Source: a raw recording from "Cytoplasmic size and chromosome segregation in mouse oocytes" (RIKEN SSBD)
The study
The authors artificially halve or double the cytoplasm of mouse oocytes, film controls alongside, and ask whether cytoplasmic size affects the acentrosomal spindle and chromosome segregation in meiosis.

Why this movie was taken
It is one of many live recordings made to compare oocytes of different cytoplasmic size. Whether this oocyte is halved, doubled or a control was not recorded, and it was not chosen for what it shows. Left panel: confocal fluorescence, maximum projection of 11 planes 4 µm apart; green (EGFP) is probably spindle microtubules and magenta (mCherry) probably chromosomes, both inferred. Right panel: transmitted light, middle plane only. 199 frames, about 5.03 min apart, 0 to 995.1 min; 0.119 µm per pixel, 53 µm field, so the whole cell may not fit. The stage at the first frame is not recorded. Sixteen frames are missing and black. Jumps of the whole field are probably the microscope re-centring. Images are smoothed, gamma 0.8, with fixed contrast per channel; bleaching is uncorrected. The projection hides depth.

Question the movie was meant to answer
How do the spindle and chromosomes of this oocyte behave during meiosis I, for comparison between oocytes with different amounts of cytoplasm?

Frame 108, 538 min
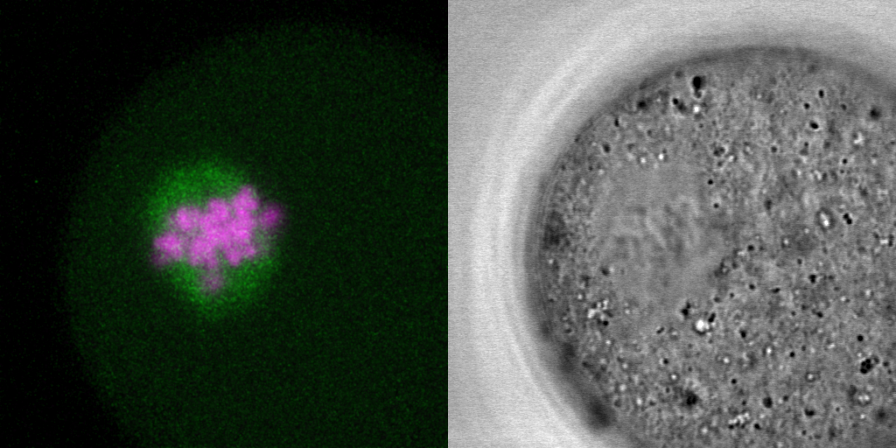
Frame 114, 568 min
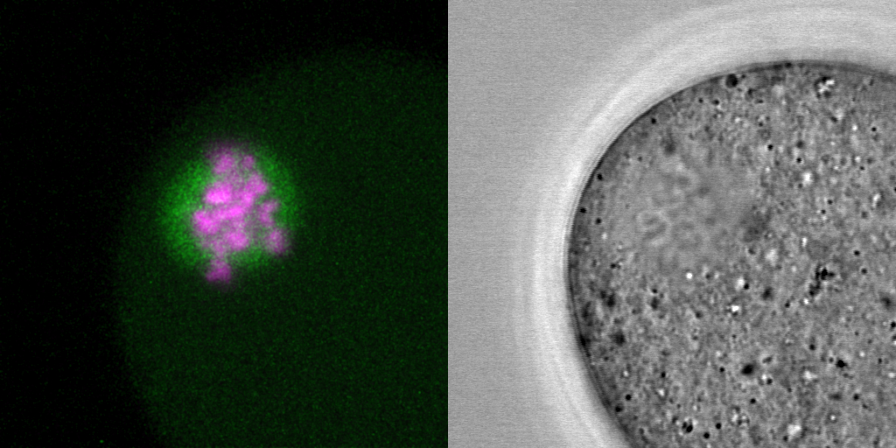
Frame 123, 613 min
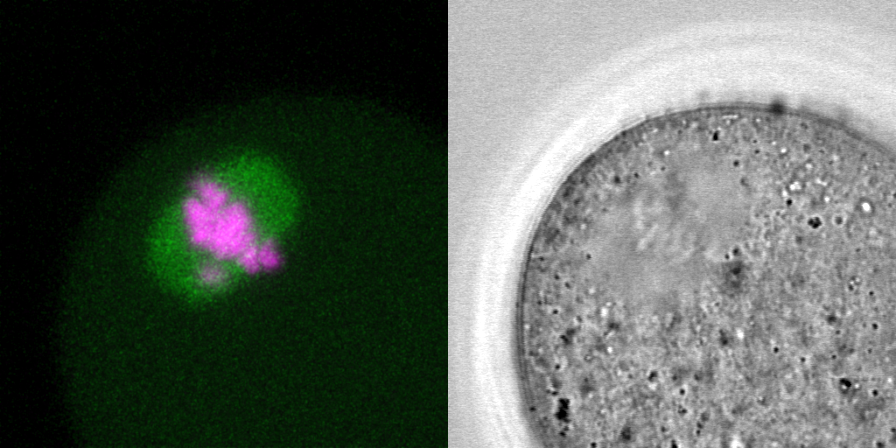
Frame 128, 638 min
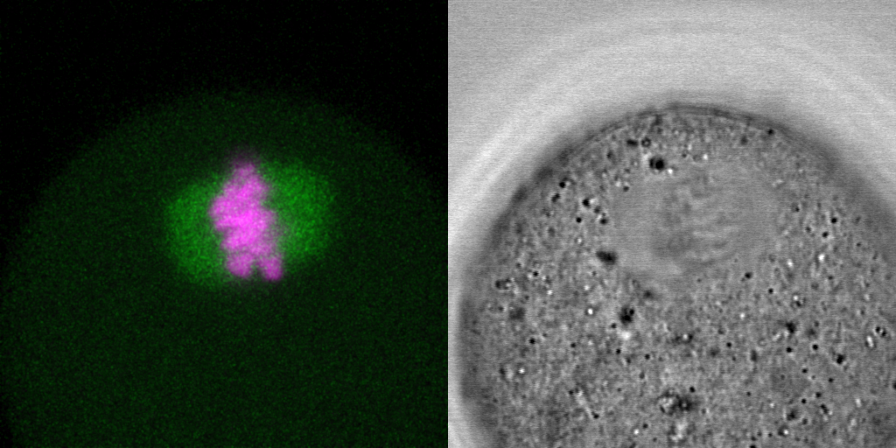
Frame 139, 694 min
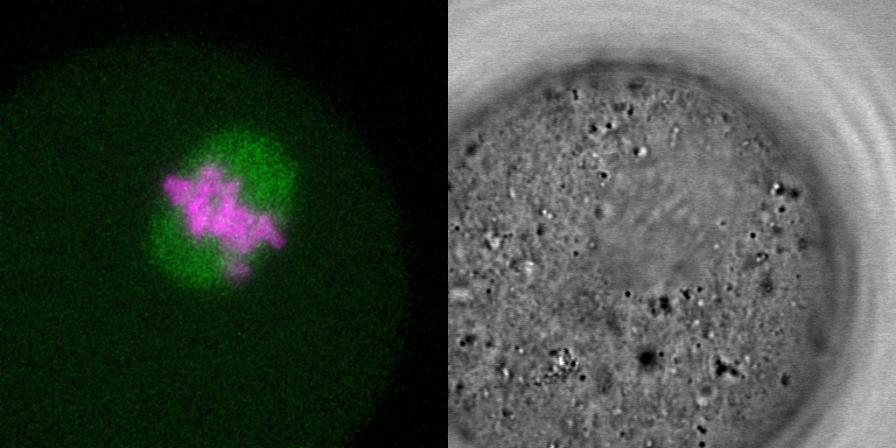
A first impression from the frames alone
Plate compactness does not predict anaphase: several compact plates pass without division, then homologues part after more wobble. Frames: fairly compact, side-on plates appear near 422-432, 638, 779 and 819 min, yet only the last is followed within about an hour by separation (probable at 869-874, clear at 880 min). Bodies still protrude from the chromosome group at about 849 min, although spindle tilt may explain that. Established: unattached kinetochores signal through the spindle checkpoint and restrain APC/C. Inference: something other than visible alignment gates division here, such as one unstable kinetochore, slow checkpoint silencing, low APC/C activity, or eventual slippage. If this cell really has halved cytoplasm, as its roughly 57 µm width suggests, a stricter checkpoint is one attractive reading. Phototoxicity or culture stress is the main competitor.

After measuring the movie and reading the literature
Tidy chromosome plates appear hours before division
In one small mouse egg cell the chromosomes line up in a thin plate more than once before they finally separate, but stray chromosomes show beside many of these plates, and how many plates count as fully tidy depends on where the line is drawn.

A mouse oocyte spends hours in its first meiotic division pulling paired chromosomes into a plate, and only then separates them. The first reader noticed that the second oocyte in this movie makes several tidy plates, yet only the last leads promptly to division.

What cannot be tested comes first. The movie is a projection of one cell, with no checkpoint, cyclin or securin reporter, no depth stack and no matched control. What holds division back is therefore not shown.

The thin plates are real. The plate before division (frames 162-169) is no thinner than at 85-92 or 125-134, so compactness in projection does not announce anaphase in this cell. But thin is not aligned. At 81-85 a chromosome body sits about 5 µm off the plate in 4 of 4 side-on frames. At 125-134 none of 9 side-on frames shows one, yet at 135-143 all 8 do. Alignment was not lasting, or the projection had hidden a body.

How many clean plates pass without division depends on the cut-off: one at 3.0 or 3.5 µm, three at 4.0 or 4.5 µm. At all eight cut-offs tried, at least one clean plate ends more than 200 min before separation. The reader's "several" is therefore neither refuted nor secure.

A long lag is not surprising. In mouse oocytes securin loss begins about three hours before polar body extrusion, before full alignment, and separase acts only at the end; cyclin B1 loss takes nearly four hours in half oocytes. L6 also has thin plates two to three hours before division. However, the comparison is not a match: the first clean run precedes separation by 236-443 min here, 156-217 min in L6 (found at six of eight cut-offs) and 96-111 min in L29 (four of eight). This cell has the longest lag, and it is slow overall: about 680 min from prometaphase to separation.

The simplest reading is slow or unstable biorientation, with bivalents leaving the plate, plus the ordinary lag; I give this about one half. Tilt exaggerates the scatter, most clearly just before anaphase. Stress is untested. A stricter checkpoint in a half-sized cell is compatible with the 57.5 µm diameter and the study's abstract, but that abstract also says small oocytes biorient better, which this one does not show, and the larger L4 is slow too.

Loose timing between visible alignment and anaphase is known; the nearest paper opened is PMC8280194. What is left is one cell's sequence of plates. Low interest.

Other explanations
1. Projection and tilt: probability about 0.6 as a partial cause. For: thickness falls as projected aspect rises (L4 rho -0.88; main -0.29; L6 -0.22 and L29 -0.02, both not significant); a body in front of or behind the plate would be invisible, so the clean plates may not be clean. Against: bodies persist in side-on frames only (24 of 28 side-on frames over 81-85, 93-116, 135-143, 158-161).
2. Stricter checkpoint in a half-sized cell: about 0.25. For: 57.5 µm is about 45% of the volume of an assumed 75 µm oocyte; the abstract says nuclear factors are less diluted in small cytoplasm; one bivalent restrains halves for hours. Against: treatment unrecorded, one cell, no matched control; the abstract also says small oocytes biorient more efficiently, which this cell does not show; L4, a larger cell by fit (63-64 µm), is undivided at least 660 min after breakdown.
3. Light or culture stress, or poor quality: about 0.35. For: slow course, and slow L4. Against: L6 and L29, at the same frame spacing, divided after about 7.5 h, but on another date. No low-light control.
4. Checkpoint slippage with misaligned chromosomes: about 0.1. Against: 0/7 side-on frames with a body at 162-169 and two compact groups at 176; bodies hidden in depth and bodies at 158-161 (4/4) count for it.
5. Segmentation, averaging or repeated frames: below 0.05; bodies are visible by eye and no duplicates were found.
These overlap and do not sum to one.

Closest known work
Nearest, opened: PMC8280194. Mouse meiosis I; securin and cyclin B1 destruction starts before full alignment, about 3 h before extrusion; separase active only in the last 20-30 min. Same: visible alignment and anaphase are loosely linked in time. Differs: reporter averages, no repeated plates described in the passages read. Left as new: only one cell's sequence of thin plates with bodies leaving again, with no mechanism.
PMC3220673 (opened): half-volume oocytes; one bivalent sustains the checkpoint; cyclin B1 loss lasts about 3.8 h. No plate dynamics in the passages read.
PMC12457643 (opened): Kif11-haploinsufficient oocytes, poor spindle elongation then delayed or blocked anaphase. Genetic cause.
PMC3898714 (opened): many bivalents undergo rounds of error correction; weak response to a few misaligned chromosomes.
PMC10965688 (opened): the terms searched gave no match.
PMC5665484, PMC7125192: abstract openings only.
From memory, not tested: Lane and Jones 2017 on reduced-volume oocytes; not found.

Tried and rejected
The first segmentation script returned nothing and was rewritten. Plate thickness alone was rejected: it depends on tilt and misses single detached bodies. Off-plate peaks were counted instead, with the visible body at 81-85 as positive control. My first version relied on one 3.5 µm cut-off, with frames 127 and 167 just under it (3.49, 3.45); the cut-off sweep showed that "one clean plate, not several" does not hold at 4 µm, and that L6 has no clean run of at least 4 frames at 3.0 or 3.5 µm, so the claim that its lag matches was withdrawn. Circle fits for L6 and L29 were unreliable and are not used. Searches for the source paper and the reduced-volume APC paper failed. All ten searches were used.

